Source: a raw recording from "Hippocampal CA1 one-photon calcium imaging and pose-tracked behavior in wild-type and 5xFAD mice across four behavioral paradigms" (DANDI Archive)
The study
The authors imaged dorsal CA1 in freely moving wild-type and 5xFAD (Alzheimer's model) mice, in open fields and a contextual fear task, some with the NMDA-receptor blocker MK-801. The collection is for asking how CA1 cells represent place, movement, objects and context across days, genotypes and treatments.

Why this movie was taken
It is one of 201 sessions, not chosen for its content. Wild-type female F30, 11 months old, is back in the chamber where she got a footshock, then saline (control), 7 days earlier; she first explored it a week before that. No shock or injection today. A head-mounted miniscope views CA1 through a GRIN lens; GCaMP6s brightens as calcium rises in active neurons. Left: fluorescence, fixed contrast. Right: local dF/F above each pixel's 30th percentile, diffuse background removed, black 0 to white +27.9%; field-wide changes show only on the left. 178 frames, 0-59.43 s, starting 8 s into the session; each averages 10 raw frames (about 0.33 s), so faster events are blurred. Rigid motion correction; no bleaching correction. Pixels 2.5 µm. Behaviour is not shown; scored freezing: 4.7-6.6, 17.1-24.4, 27.4-31.7 s, then repeated bouts from 34.2 s.

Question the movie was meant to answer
Which CA1 cells are active during re-exposure, when, and does activity vary with movement or freezing?

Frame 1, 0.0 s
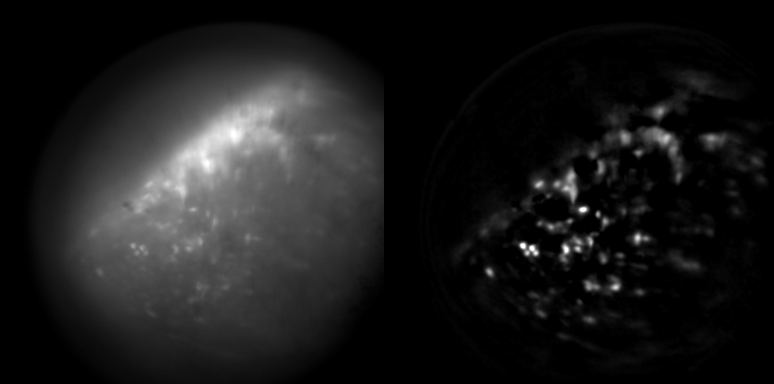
CA1 pyramidal neurons, packed in a thin cell layer under the lens, carry the hippocampal output being sampled here. CA3 and entorhinal inputs drive them, local interneurons hold most of them quiet, and when a cell fires, often in a burst, calcium enters through voltage-gated channels and GCaMP6s brightens, then takes a second or more to fade. The CAG promoter is not specific to pyramidal cells, so a given bright spot is only probably one. In other work, sparse subsets of CA1 cells fire for particular places and contexts, and ensembles active during fear learning can be re-engaged when the animal returns. This session asks which cells are active in the once-shocked chamber, and whether activity differs between movement and freezing.

Eight seconds into re-exposure, before the first scored freezing bout, a scattered minority of cells already has raised calcium. The strongest are compact, soma-sized spots: a tight group of four neighbours and a single cell nearer the bright oblique band, with weaker cells between. Because the indicator decays slowly, some of this may reflect firing just before the frame. The band itself gives broad, smeared signals, probably overlapping out-of-focus cells and neuropil where tissue is dense or tilted. Dark regions are not necessarily empty: silent or steadily active cells would both disappear from the dF/F. One frame cannot yet link any cell to place, memory or movement.

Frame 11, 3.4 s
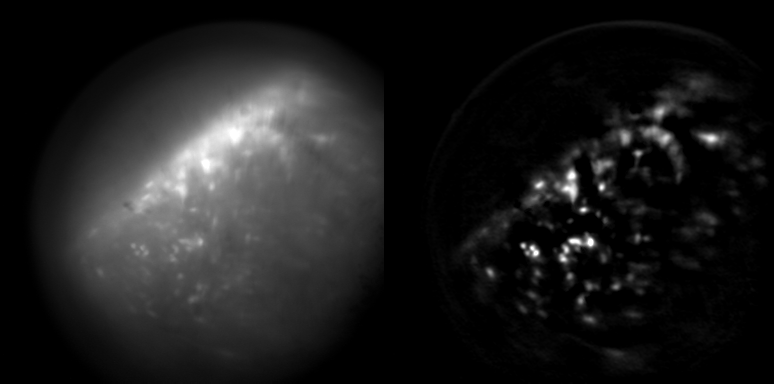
CA1 activity is passing between small subsets of cells while others stay active, with no sign of the whole layer switching on together. A curved cluster of neighbours beside the four-cell group gains calcium at both of its ends by 0.7-1.0 s, then more slowly along its upper edge from 1.7 s, and it is still bright at 3.4 s. The single cell near the oblique band fades gradually, and a pair deeper in the field, after one member peaks near 1.0 s, has dimmed by the end, as expected when firing stops and GCaMP6s slowly decays. The four-cell group does not act as a unit: one member holds or gains calcium over three seconds, probably by firing again, while another loses about half its rise and the other two about a quarter to a third, which slow calcium clearance alone could explain.

Beyond the band's far end, a broad patch brightens between 2.7 and 3.4 s. The lens rim also shows up around then, so slight brain motion or refocusing could contribute.

All this precedes the first scored freezing bout, while her body-motion index is high. The turnover would fit place cells handing over as she moves, but her position is unknown.

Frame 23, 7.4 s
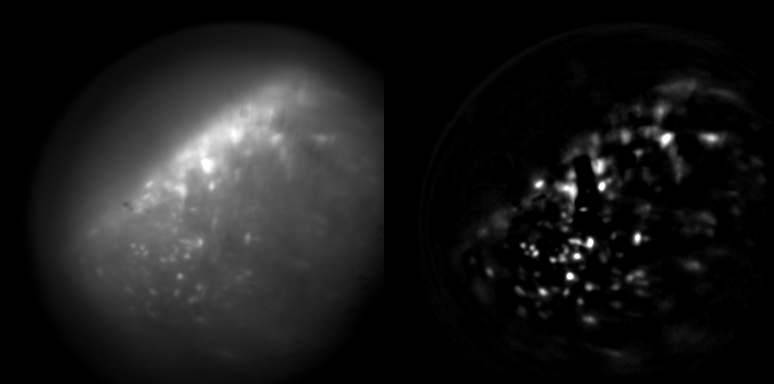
Entering the first scored freezing bout, 4.7-6.6 s, does not silence CA1; a partly new subset of cells takes over, and most of it is recruited before or just as she stops. A cell below the curved cluster and one at the band's far end gain calcium between 3.4 and 4.0 s, before the bout, and an isolated cell to the cluster's right rises sharply by 4.7 s. A cell inside the cluster begins to brighten at 4.7 s and is strong by 5.4 s, while the four-cell group and the cluster's upper edge weaken.

The three earlier recruits are still bright at 7.4 s, after freezing ends, so they probably fired repeatedly and are not simply freezing-locked. Staying in one place could keep place-tuned inputs active; immobility, context recall or sharp-wave-ripple reactivation are other possibilities, and this sampling is too slow to resolve ripples.

Behind these cells, fluorescence across the whole field peaks near 5.0 s, just after freezing begins, then drops about 8% by 7.4 s. That is too broad for single cells; waning neuropil and out-of-focus activity, blood flow or focus could all cause it. The diffuse far-end patch fades gradually from 4.0 s, and the lens rim is gone by 6.7 s, so focus may explain only part of that patch.

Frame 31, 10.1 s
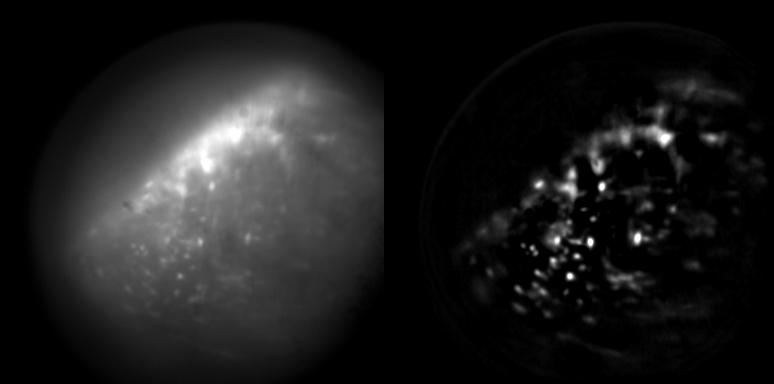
With freezing over, she is moving vigorously by her body-motion index, and CA1 recruits cells quickly, exchanging some while holding others on. At the curved cluster's upper left, a cell begins to gain calcium at 8.4-8.7 s and is bright by 9.4 s, while the four-cell group and the cell inside the cluster fade. A cell at the cluster's lower left peaks around 8.7 s, then weakens. The three cells recruited around the freezing bout stay bright, and the isolated one strengthens by 9.1 s. This persistence outlasts one GCaMP6s decay, so continued firing is likely, and it further weakens any simple link between these cells and freezing.

A diffuse, branched patch below the isolated cell builds from 8.4 to 9.1 s, and the far half of the band brightens more broadly by 9.7 s. Shared input to dendrites and neuropil, or several out-of-focus cells, could produce this. Fluorescence across the whole field recovers over the same seconds, by about 7% from 8.1 to 9.4 s, so a general rise in background activity that accompanies movement is a good candidate, with focus or blood flow as alternatives. Handover between place cells now has the movement it needs, but without her position it remains untested.

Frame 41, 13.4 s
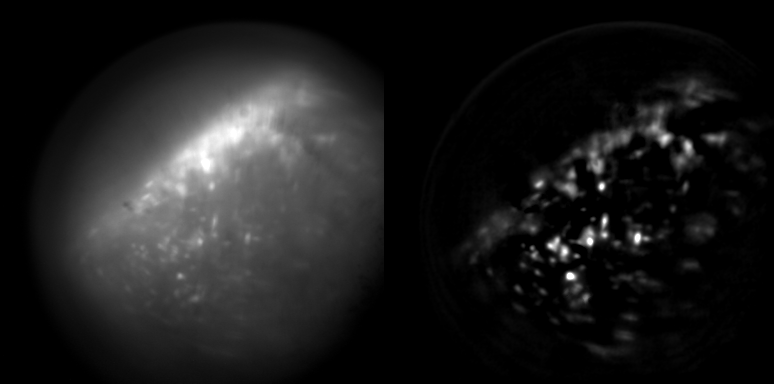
CA1 recruits another small set of neighbours around 12.1 s, midway between two freezing bouts and while she keeps moving, so the active ensemble turns over within one scored behavioural state. The cell at the curved cluster's upper left dims by 11.1 s, then two sources beside its position brighten, one by 12.1 s and the other through 13.4 s, and both stay bright. Between the cluster and the isolated cell, a compact source appears by 12.1 s and an elongated one just above it strengthens from 12.4 to 13.4 s. It could be one tilted cell, a proximal dendrite or two overlapping cells.

The isolated cell and the one below the cluster remain bright, probably through continued firing, while the far-end cell weakens somewhat. The branched patch below the isolated cell fades, consistent with a passing episode of shared input.

The lens rim and a diffuse patch at the band's near end rise together around 11.8-12.8 s, suggesting slight movement or refocusing. The compact recruits outlast that shift, which favours real calcium entry. Her body-motion index stays high throughout, so place-driven handover is plausible, but her position is unknown.

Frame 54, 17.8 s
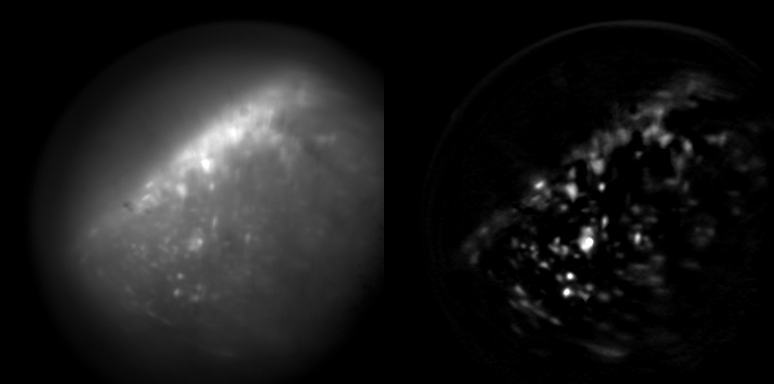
CA1 is already changing its active subset before the second freezing bout begins at 17.1 s, while her body-motion index is near its highest, so this handover cannot simply be a response to immobility. Between 15.8 and 16.5 s, the compact source between the curved cluster and the isolated cell becomes much brighter and broader, and it stays so through 17.8 s. A soma does not swell this way; an adjacent cell has probably joined, or stronger firing is adding out-of-focus light from the same cell.

The pair beside the cluster, the elongated source and the isolated cell fade over several seconds, as expected when firing slows and calcium clears. Just beyond the cell below the cluster, another cell starts to gain calcium by 15.4 s, is bright by 17.1 s and strengthens by 17.8 s, and a source beside the band rises at 16.5-16.8 s. Both lead the scored bout, so at most they accompany slowing down, and one bout cannot establish even that.

Peripheral streaks appear and the lens rim begins to show by 17.8 s, just as fluorescence across the whole field starts to fall. The streaks may be real processes or cells, but the rim is more likely a by-product of that general dimming than new firing.

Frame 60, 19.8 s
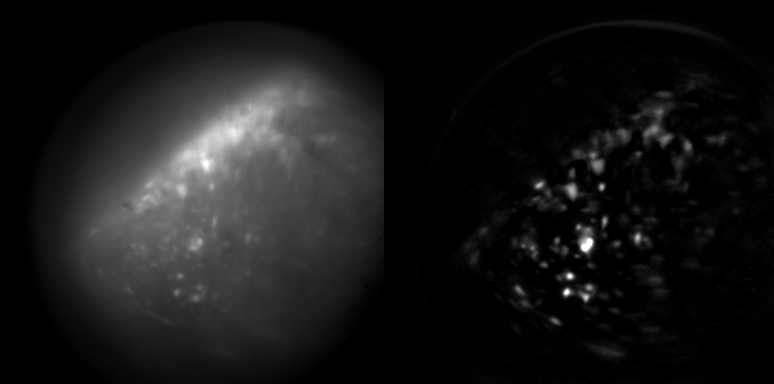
CA1 quietens within about two seconds of the second freezing bout: recruitment, brisk as she stops, slows, while most cells already active hold their calcium. At the same time fluorescence across the whole field drops about 8% between 17.8 and 19.8 s, evenly in every quadrant, as her body-motion index falls to nearly zero. A drop this broad suggests that background activity in neuropil and out-of-focus cells wanes when movement stops, but blood flow or a change of focus could also produce it, as one-photon background has all these sources (PMC5871355). In-focus texture keeps its contrast, which argues against a large focus change.

The broad source between the curved cluster and the isolated cell stays bright throughout, over three seconds after it strengthened, so repeated firing is likely. Its raw fluorescence shows a small bright spot within a larger patch, which favours overlapping neighbours over one cell.

Recruitment continues locally. Beside the recently recruited cell below the cluster, a few neighbours gain calcium from about 18.5-19.1 s and are clearly brighter by 19.8 s, while that cell dims slightly. The source beside the band also weakens despite continued freezing, so its earlier rise was not a sustained freezing signal. If she is still, unchanged place and sensory input could stabilise the ensemble; context recall or reactivation could also contribute.

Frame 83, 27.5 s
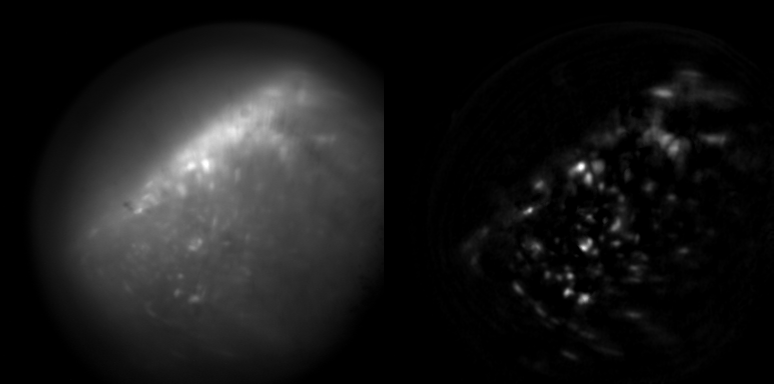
CA1 stays subdued through the second freezing bout and picks up again as she starts to move. Fluorescence across the whole field falls to about 17% below its pre-freezing level by 24.2 s, the end of the bout, then recovers about 12% by 27.5 s as her body-motion index rises. Bleaching cannot reverse, so much of the fall must be reversible: probably shared neuropil and out-of-focus activity tied to movement, with blood flow and focus still possible.

Within the bout single cells change slowly. The broad source between the curved cluster and the isolated cell declines and resolves into two unequal lobes, strengthening the case for overlapping neighbours. A cell between it and the isolated cell gains calcium by 21.2-22.2 s, stays bright until about 25.5 s, then fades. A soft patch over the cluster swells at 23.5-24.8 s then fades, probably neuropil or a deeper cell.

Within the band, a cell and its neighbour rise from 21.2 to 23.5 s, remain active after freezing ends, and are stronger by 27.5 s as the next bout starts. Spanning both states, their activity does not track freezing alone; a stable place or context input is possible. New recruitment stays sparse until about 26.3 s, then surges during movement, with cells at the band's near end and deep in the field gaining calcium by 27.5 s. The broad far-end brightening arrives with that general recovery.

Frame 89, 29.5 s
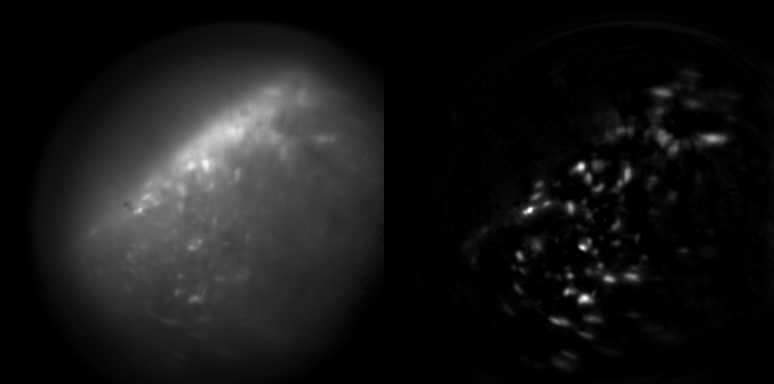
CA1 reorganises faster around the start of the third freezing bout than at any earlier moment, and the surge begins before she stops. The recruitment is staggered. A cell at the band's near end and one deep in the field are already rising at 27.5 s and brighten sharply by 27.9-28.2 s. Two elongated sources in the deeper field follow at 27.9-28.5 s, then a cell inward of the band and a streak-like pair by 28.5-28.9 s. A smaller neighbour of the near-end cell joins by 29.2 s. Nearly all remain bright at 29.5 s, while the band cell recruited during the second bout keeps most of its calcium and its neighbour starts to fade.

Spread over more than a second, this is not one synchronous burst. The second bout also opened with recruitment that had begun before it, so these flurries may mark the change from moving to stopping more than freezing itself. Inputs begun during movement, small head movements, context recall or internally generated reactivation could drive them.

Fluorescence across the whole field falls again, by about 7% from 27.5 to 29.5 s, repeating the dimming seen when she froze before. The band's far-end haze shrinks into discrete spots as this diffuse background recedes.

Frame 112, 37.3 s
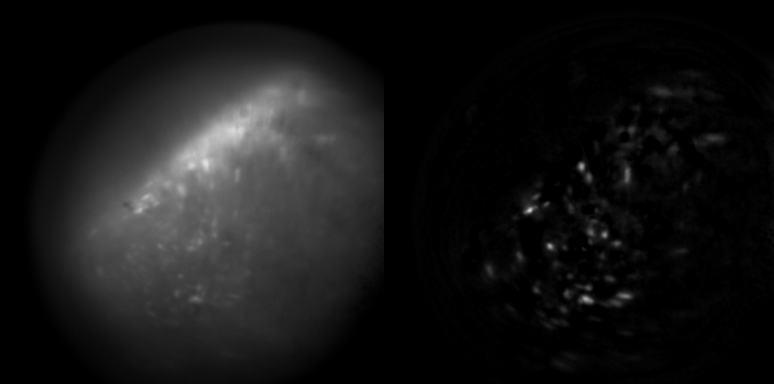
CA1 settles for the rest of the third freezing bout, then replaces much of its active subset from about 33 s, as a spell of strong movement gives way to the next bout. Few new cells join before 31.7 s. The earlier recruits fade at different rates: the deeper elongated pair is already weaker by 30.9 s, the streak-like pair holds longer, and the brightest cell in the middle of the layer dims steadily from 30.9 s to under half by 33.6 s, consistent with firing slowing and GCaMP6s decaying.

By 33.6 s, before freezing resumes at 34.2 s, neighbouring mid-layer cells have begun to brighten. By 34.6 s they form a compact cluster, with a separate pair to one side and new neighbours around a still-active deeper cell. Elongated deeper sources peak near 35.9 s, after which recruitment nearly stops and most recruits dim by 37.3 s.

Fluorescence across the whole field repeats its earlier pattern, reaching a low near 31.6 s in freezing, rising about 9% by 34.2 s with movement, then declining. The near-end cell and the band pair stay active throughout, fixed in place, which argues against sideways slippage, though a focus change could contribute. A move to a new spot, head turning or shifting context recall could drive the handover.

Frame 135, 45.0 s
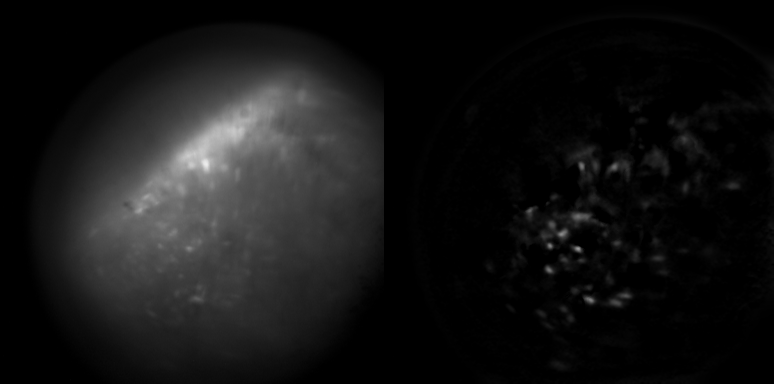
CA1 passes activity between close neighbours while an older subset slowly lets go, during a stretch of repeated freezing bouts with little body movement. A mid-layer cell gains calcium by 37.9 s, during the bout at 36.9-39.7 s, and dims by 40.0 s; by 41.0 s the cell beside it has become the brighter of the two, and it stays strong through 43.6 s. Another mid-layer cell dims around 40.0 s and brightens again at 40.6-41.0 s, so it probably fired anew. This exchange spans a one-second pause in freezing and the start of the next bout, at 40.7 s. From about 42.6 to 45.0 s, several cells between these and the band's near end join, both before and after the brief gap at 43.2-43.6 s, so neither starting nor ending a bout is needed for recruitment.

The deeper curved group peaks near 38.6 s, then fades over about six seconds as the near-end cell and band pair weaken. That is slower than one GCaMP6s decay, suggesting tapering firing.

Soft patches spread below the band pair from 40.0 s, and near the band's far half by 43.3 s. Neuropil or deeper cells could cause these. Fluorescence across the whole field, now about a fifth below its starting level, barely changes from bout to bout, as her movement also varies little.

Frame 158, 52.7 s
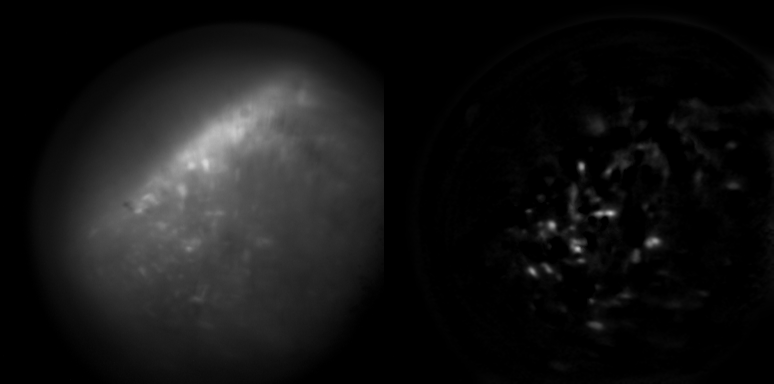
CA1 shifts its activity to a new mid-layer subset as the deeper curved group goes quiet, and some cells appear to fire again after a pause, although she is freezing for nearly the whole interval. On the side away from the band's near end, a cell rises gradually from 46.3 s, peaks near 50.0 s and is dimmer by 52.7 s, probably reflecting a few seconds of repeated firing. Short elongated neighbours toward the near end join by 47.7-49.0 s and persist, while another deeper cell appears at 50.7-51.4 s and strengthens.

A horizontal mid-layer source brightens at 46.3 s, weakens by 50.0 s and returns as two lobes at 51.4 s, so it probably contains two neighbouring cells with partly separate firing. Two other mid-layer cells also dim and recover, at different times, which favours cell-specific input over one shared surge.

The returns at 50.7-52.0 s all fall inside one freezing bout, 47.4-52.8 s, with her body-motion index close to zero. Moving to a new place therefore cannot explain this part of the exchange; head turning too small to register, changing context recall or internally generated activity could. In other work CA1 place cells keep encoding location during immobility, and some raise their firing as arousal shifts (PMC13400744).

Soft curved signals nearby could be processes, neuropil or deeper cells, with focus drift contributing.

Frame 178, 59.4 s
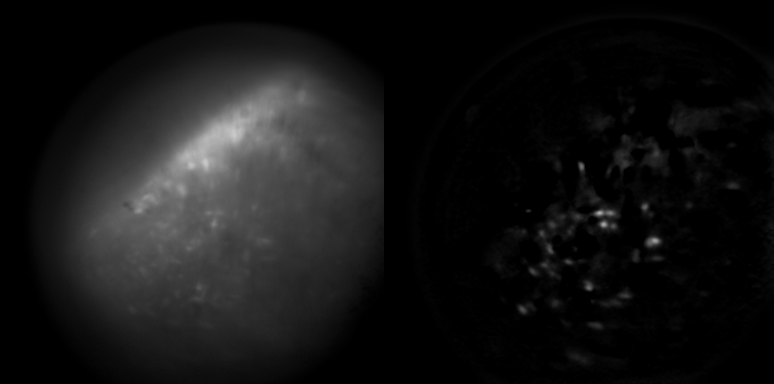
CA1 keeps handing activity between neighbours to the end of the recording. The two-lobed horizontal source stays active, and just deeper to it a second pair begins to gain calcium by 55.1 s, about a second into the freezing bout of 54.1-57.6 s. Its stronger member peaks around 56.7 s and is still bright at 59.4 s, also standing out in raw fluorescence, so these are probably separate cells with sustained firing. Meanwhile, the compact mid-layer group bright at 52.7 s fades by 55.1 s. The cell farther from the band's near end that peaked near 50.0 s surges again from 54.1 s, peaks at 55.4 s, then subsides, consistent with a renewed bout of firing followed by calcium clearance.

One cell joins by 58.4 s and two deeper ones by 59.4 s. Existing sources hold their positions, which argues against sideways slippage, but the spreading soft haze could be neuropil or a focus change.

Across the minute, small overlapping ensembles replaced one another, faster while she moved in the first half and more slowly in the mostly frozen second half. Movement, place, sensory and context input could all contribute, but without her position or repeated visits they cannot be fully separated, nor any cell called a memory cell.

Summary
CA1 neurons, mostly pyramidal cells, combine CA3 and entorhinal input under local inhibition. When a cell fires, calcium enters and GCaMP6s brightens, then fades over about a second or more. Through this minute of re-exposure, small, partly overlapping sets of cells replaced one another while most of the field showed no local rise. At 0 s a four-cell group and a single cell near the band led. By 10.1 s separate cells, recruited around the first freezing bout, had taken over and stayed active after it. A mid-layer source strengthened at 15.8-16.5 s, before the second bout, and dominated at 19.8 s. A surge of recruitment began just before the third bout (27.4 s) and was staggered through its first two seconds; much of that set was replaced by 37.3 s. Neighbouring mid-layer cells then exchanged activity, and some brightened again, until a two-lobed source and a pair beside it led at 59.4 s. Behind the single cells, fluorescence across the whole field dropped as she froze and recovered as she moved. Movement-related drive, shifting place, sensory or context input, and local inhibition limiting participation probably combine in this pattern.

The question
The movie answers much of this. It shows which resolvable sources gain calcium and roughly when, although overlap in the band leaves many cells unseparated. Activity does vary with movement. Field-wide fluorescence fell about 7% during the first scored bout, 16% during the second and 12% during the third, and recovered partly between them; the later bouts, with little movement around them, changed it by 5% or less. New local rises followed her body-motion index (rank correlation about 0.7 in 2 s steps, also after removing the slow trend). In the first 34 s they came about half as often during freezing as outside it, roughly 4 against 8 per second over some 160 sources; afterwards the rates were equal. Four other mice in the same test also showed fewer new rises while freezing, though the link to motion was weak or absent in some. Recruitment was brisk at the start of the second and third bouts and then settled, so transitions matter as well as states. No single cell tracked freezing consistently: recruits around the first bout outlasted it, and the band pair spanned the second and third. Moving to a new place cannot explain all turnover, because cells returned at 50.7-52.0 s while she was nearly motionless. Place coding is not answered, because her position is absent.

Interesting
1. The whole field dims when she freezes and recovers when she moves (24.2-27.5 s and 31.6-34.2 s). Bleaching cannot recover, and in-focus texture changes little. Shared neuropil and out-of-focus activity driven by movement or arousal is my leading explanation, but blood flow and small focus shifts are known sources of one-photon background (PMC5871355). I am confident of the pattern and moderately so of a neural cause. A calcium-independent reference wavelength, an unshocked session with matched stopping, and electrophysiology would separate movement, fear and blood flow.

2. Neighbours often become active together or in succession (12.1-13.4, 18.5-19.8, 38-43.6 s). They could share input or inhibition. Confidence is low, because brightness changes are correlated only below about 20-30 µm, the range over which scattered light mixes cells. Source-separated traces and two-photon imaging would test this.

3. Some cells stay active for many seconds: sources typically spend about 5 s above half their peak, the isolated cell about 14 s, and one band cell is still raised past 40 s. Sustained firing is likely. A steady place input could drive it, and slow calcium clearance at 11 months might prolong it. I am fairly sure of the duration, not the cause. Spike deconvolution, tracking and young controls, with electrophysiology, would help.

